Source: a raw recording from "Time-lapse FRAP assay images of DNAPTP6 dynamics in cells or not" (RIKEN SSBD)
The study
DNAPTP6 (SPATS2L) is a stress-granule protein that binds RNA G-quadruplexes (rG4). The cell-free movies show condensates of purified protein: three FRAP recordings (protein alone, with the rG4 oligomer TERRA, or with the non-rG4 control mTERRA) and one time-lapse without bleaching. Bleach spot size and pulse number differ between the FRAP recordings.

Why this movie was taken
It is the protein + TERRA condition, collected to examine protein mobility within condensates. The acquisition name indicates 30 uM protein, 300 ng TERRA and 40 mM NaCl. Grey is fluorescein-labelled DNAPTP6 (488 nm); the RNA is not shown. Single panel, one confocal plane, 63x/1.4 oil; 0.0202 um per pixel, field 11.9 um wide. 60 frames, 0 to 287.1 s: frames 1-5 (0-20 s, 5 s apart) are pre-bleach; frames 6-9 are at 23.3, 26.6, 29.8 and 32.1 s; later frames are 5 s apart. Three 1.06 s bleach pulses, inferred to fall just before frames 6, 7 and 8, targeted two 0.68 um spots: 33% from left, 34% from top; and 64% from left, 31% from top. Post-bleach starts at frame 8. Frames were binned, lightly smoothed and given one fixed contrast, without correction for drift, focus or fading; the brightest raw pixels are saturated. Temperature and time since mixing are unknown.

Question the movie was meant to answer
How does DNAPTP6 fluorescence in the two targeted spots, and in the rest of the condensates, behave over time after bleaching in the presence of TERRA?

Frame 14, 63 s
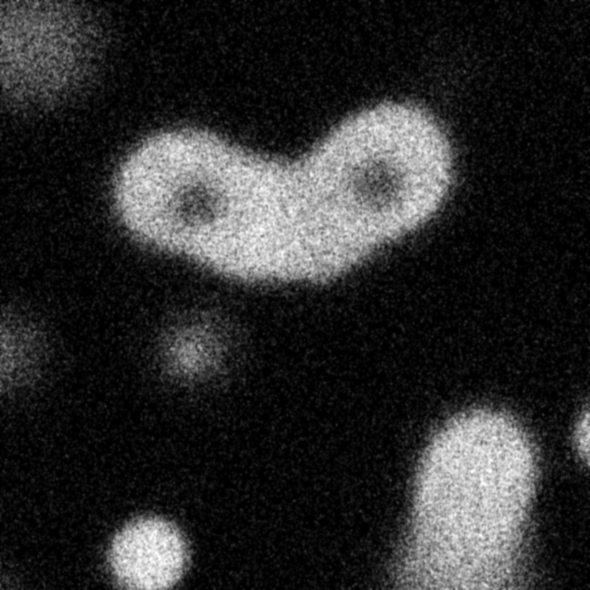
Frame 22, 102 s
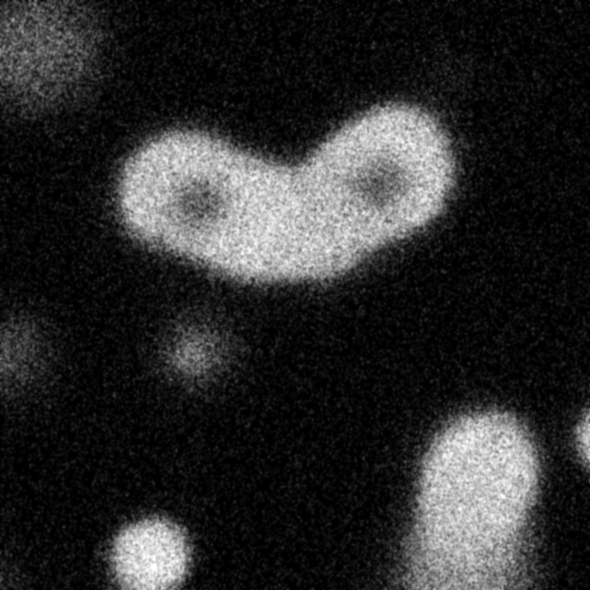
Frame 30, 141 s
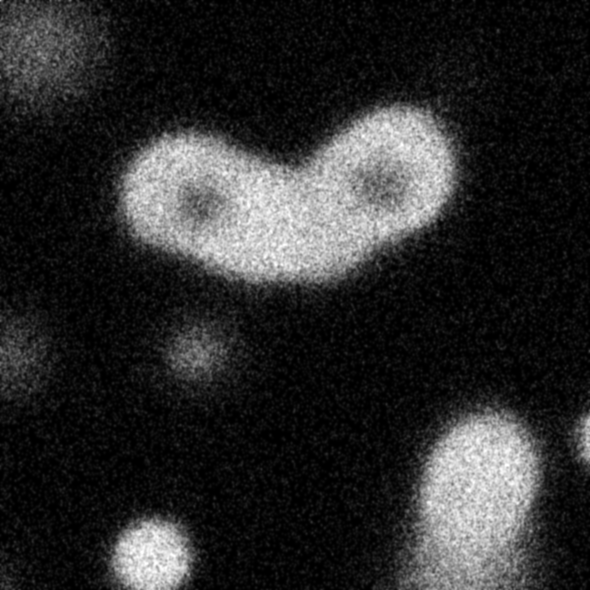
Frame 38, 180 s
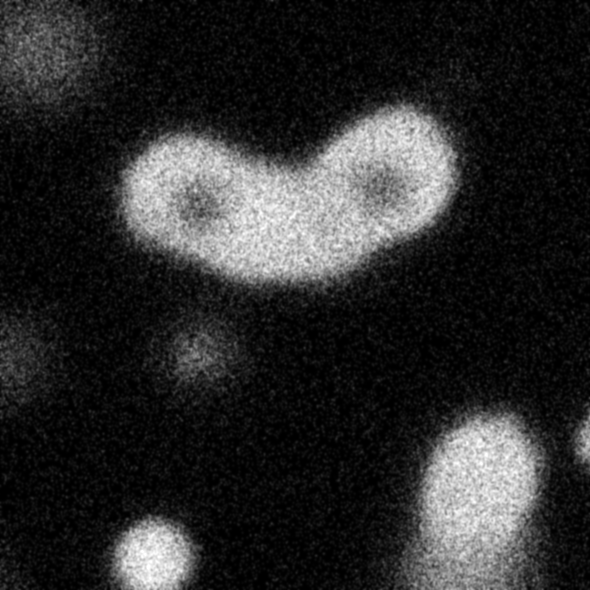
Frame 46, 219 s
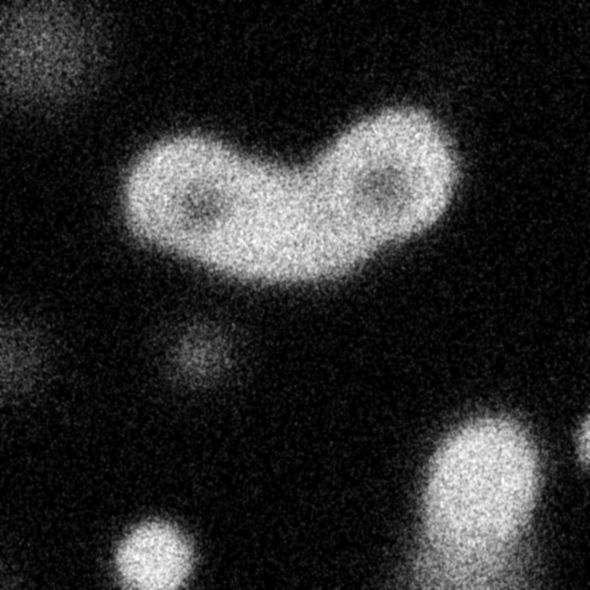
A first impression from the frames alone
DNAPTP6 spots refill from the centre without widening, and the surrounding ring does not lose signal in exchange. In the frames, both spots grow shallower but stay about 0.8-0.9 µm wide, and earlier measurements found the protein just around them brightening slightly. Diffusion within the plane only redistributes bleached molecules, so it should widen the spots and dim the ring. The plane therefore seems to gain fluorescence overall. Unbleached protein may come from above or below, or from the dilute solution through long-lived binding sites; alternatively, fluorescein may return from a dark state with no protein moving. The similar behaviour of the arms makes a local defect unlikely. If emission is returning, true mobility is even lower than the curve suggests.

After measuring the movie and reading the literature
Bleached spots fade evenly without spreading
In one DNAPTP6-plus-TERRA condensate, both bleached spots lost about 35-40% of their depth in four minutes with almost no change in width, which ordinary spreading of protein would not give; protein swapping with the surroundings or dye regaining its glow could explain it, and the movie cannot tell which.

Two tests that would settle the cause, a chemically fixed condensate and a whole-condensate bleach, cannot be run here, and a third, far-field dimming, came out against one version of protein exchange. What follows is an observation from two spots in one condensate with its cause open.

Diffusion makes a bleached spot shallower by spreading it: the spot widens and its surroundings dim. In both spots of the TERRA condensate this did not happen. Depth fell from 0.69 to 0.44 and 0.67 to 0.40, while width stayed near 0.9 um, constant to about 5%; the right spot's small trend changes sign with normalisation. Inner and shoulder deficits fell in the same proportion, so filling is proportional, not "from the centre". Blurring the first profile to the same depth widens it to 1.16-1.18 um, so spreading would have been caught.

The ring's brightening needs correcting. An unbleached condensate brightens along with it; relative to that, the left ring is flat and the right gains 3%. The ring fails to dim, but its brightening is mostly optical.

Could the single-plane recording have produced this? The focus drifts. In simulations a moved plane either widens the spot or leaves its depth unchanged, depending on the bleach cone, and no angle reproduces both results; part of the loss in integrated deficit could still be drift. Simple 3D diffusion widens the spot by 21-27% at this depth loss, so supply from above and below is disfavoured. Six decades of mixed mobilities come within about 10%.

Two explanations remain. Release-limited exchange preserves shape in simulation. If freed protein stayed in the condensate, however, its far parts should dim by about 3% or more; they dimmed 0.9 +/- 0.3%. Exchange with solution, or fluorescein returning from a dark state, fits better. I give exchange and dark-state return about 0.35 each.

Neither other movie is a conclusive repeat (0 of 2). Protein alone looks similar until it defocuses, but diffusion in so small a drop would widen the fit only 6-10%. mTERRA recovers little and its width may grow. With one field per condition and different bleach doses, no TERRA effect can be claimed.

The idea is known: the nearest opened paper predicts uniform recovery when attachment and detachment limit exchange (PMC13645380), and an unexplained uniform recovery, far faster and smaller, is reported in PGL-3 and coacervates (PMC8580480). The source paper was not found. The practical lesson: a diffusion coefficient read from this movie's recovery curve would be unreliable.

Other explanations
1. Dark-state return and 2. release-limited exchange: see above, about 0.35 each.

3. Simple 2D or 3D diffusion, including supply from above and below. At the observed loss FWHM would rise 21-27% for every bleach-cone angle tried; observed change about 5% or less. About 0.03 as sole cause. Isotropic movement and bleach geometry are assumed.

4. Focus drift over an immobile pattern. Drift is real. Wide bleach cones widen the spot (0.67x depth, FWHM +12%); narrow, column-like bleaches keep width but also keep depth (0.97-1.00x). No cone angle gives both. However, a 0.5 um shift lowers the integrated deficit to 0.6-0.85x, so some of the integrated loss could be drift. About 0.07 as sole cause.

5. Very broad mobility spread. Six decades of D give FWHM 1.02 um and almost unchanged ring, about 10% wider than seen. About 0.15.

6. Saturation or scaling: cannot raise the centre by 0.2 of pre-bleach. About 0.02; may add to small ring effects.

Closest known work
NEAREST OPENED: PMC13645380 (passages), condensate exchange with network-bound and free species: uniform recovery when attachment/detachment limits; conversion time 145 s in DNA nanostars. Same: release-limited exchange leaves no diffusion gradient. Differs: whole-droplet bleaching of DNA. LEFT AS NEW: only the case, two small spots in one protein-rG4 condensate that fill without widening, with the mechanism open.

PMC8580480 (passages): space-resolved FRAP of PGL-3 and coacervates; reports a uniform recovery of unknown cause just after bleaching, unresolved at frame intervals under 30 ms and typically under 5%. Same: uniform, not diffusion. Differs: far faster and smaller.

PMC4169462 (passages): reversible dark states distort FRAP for GFP; TMR-Halo single-phase. Differs: no fluorescein, no condensates.

PMC8205911 (passages): binding-diffusion FRAP theory; spatial data improve estimates.

PMC9758202 and PMC2667670: seen in search a check only, not opened.

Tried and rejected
Gaussian fits to raw intensities in a small window gave widths of 1.0-1.9 um with a drifting baseline, some growing in time: baseline, width and depth trade off without pre-bleach division. Discarded, but it shows how normalisation can create or hide widening. Whole-object totals are dominated by focus drift. Ring brightening as separate evidence of inflow: rejected. Protein alone as a clean repeat: withdrawn, because diffusion in a small drop would barely widen the fit. Late frames of that movie: unused, the edge defocuses. Log-time kinetics fit worse than exponential; exponential and 2D-diffusion time courses are not separable. One simulation returned nothing and was rerun smaller.

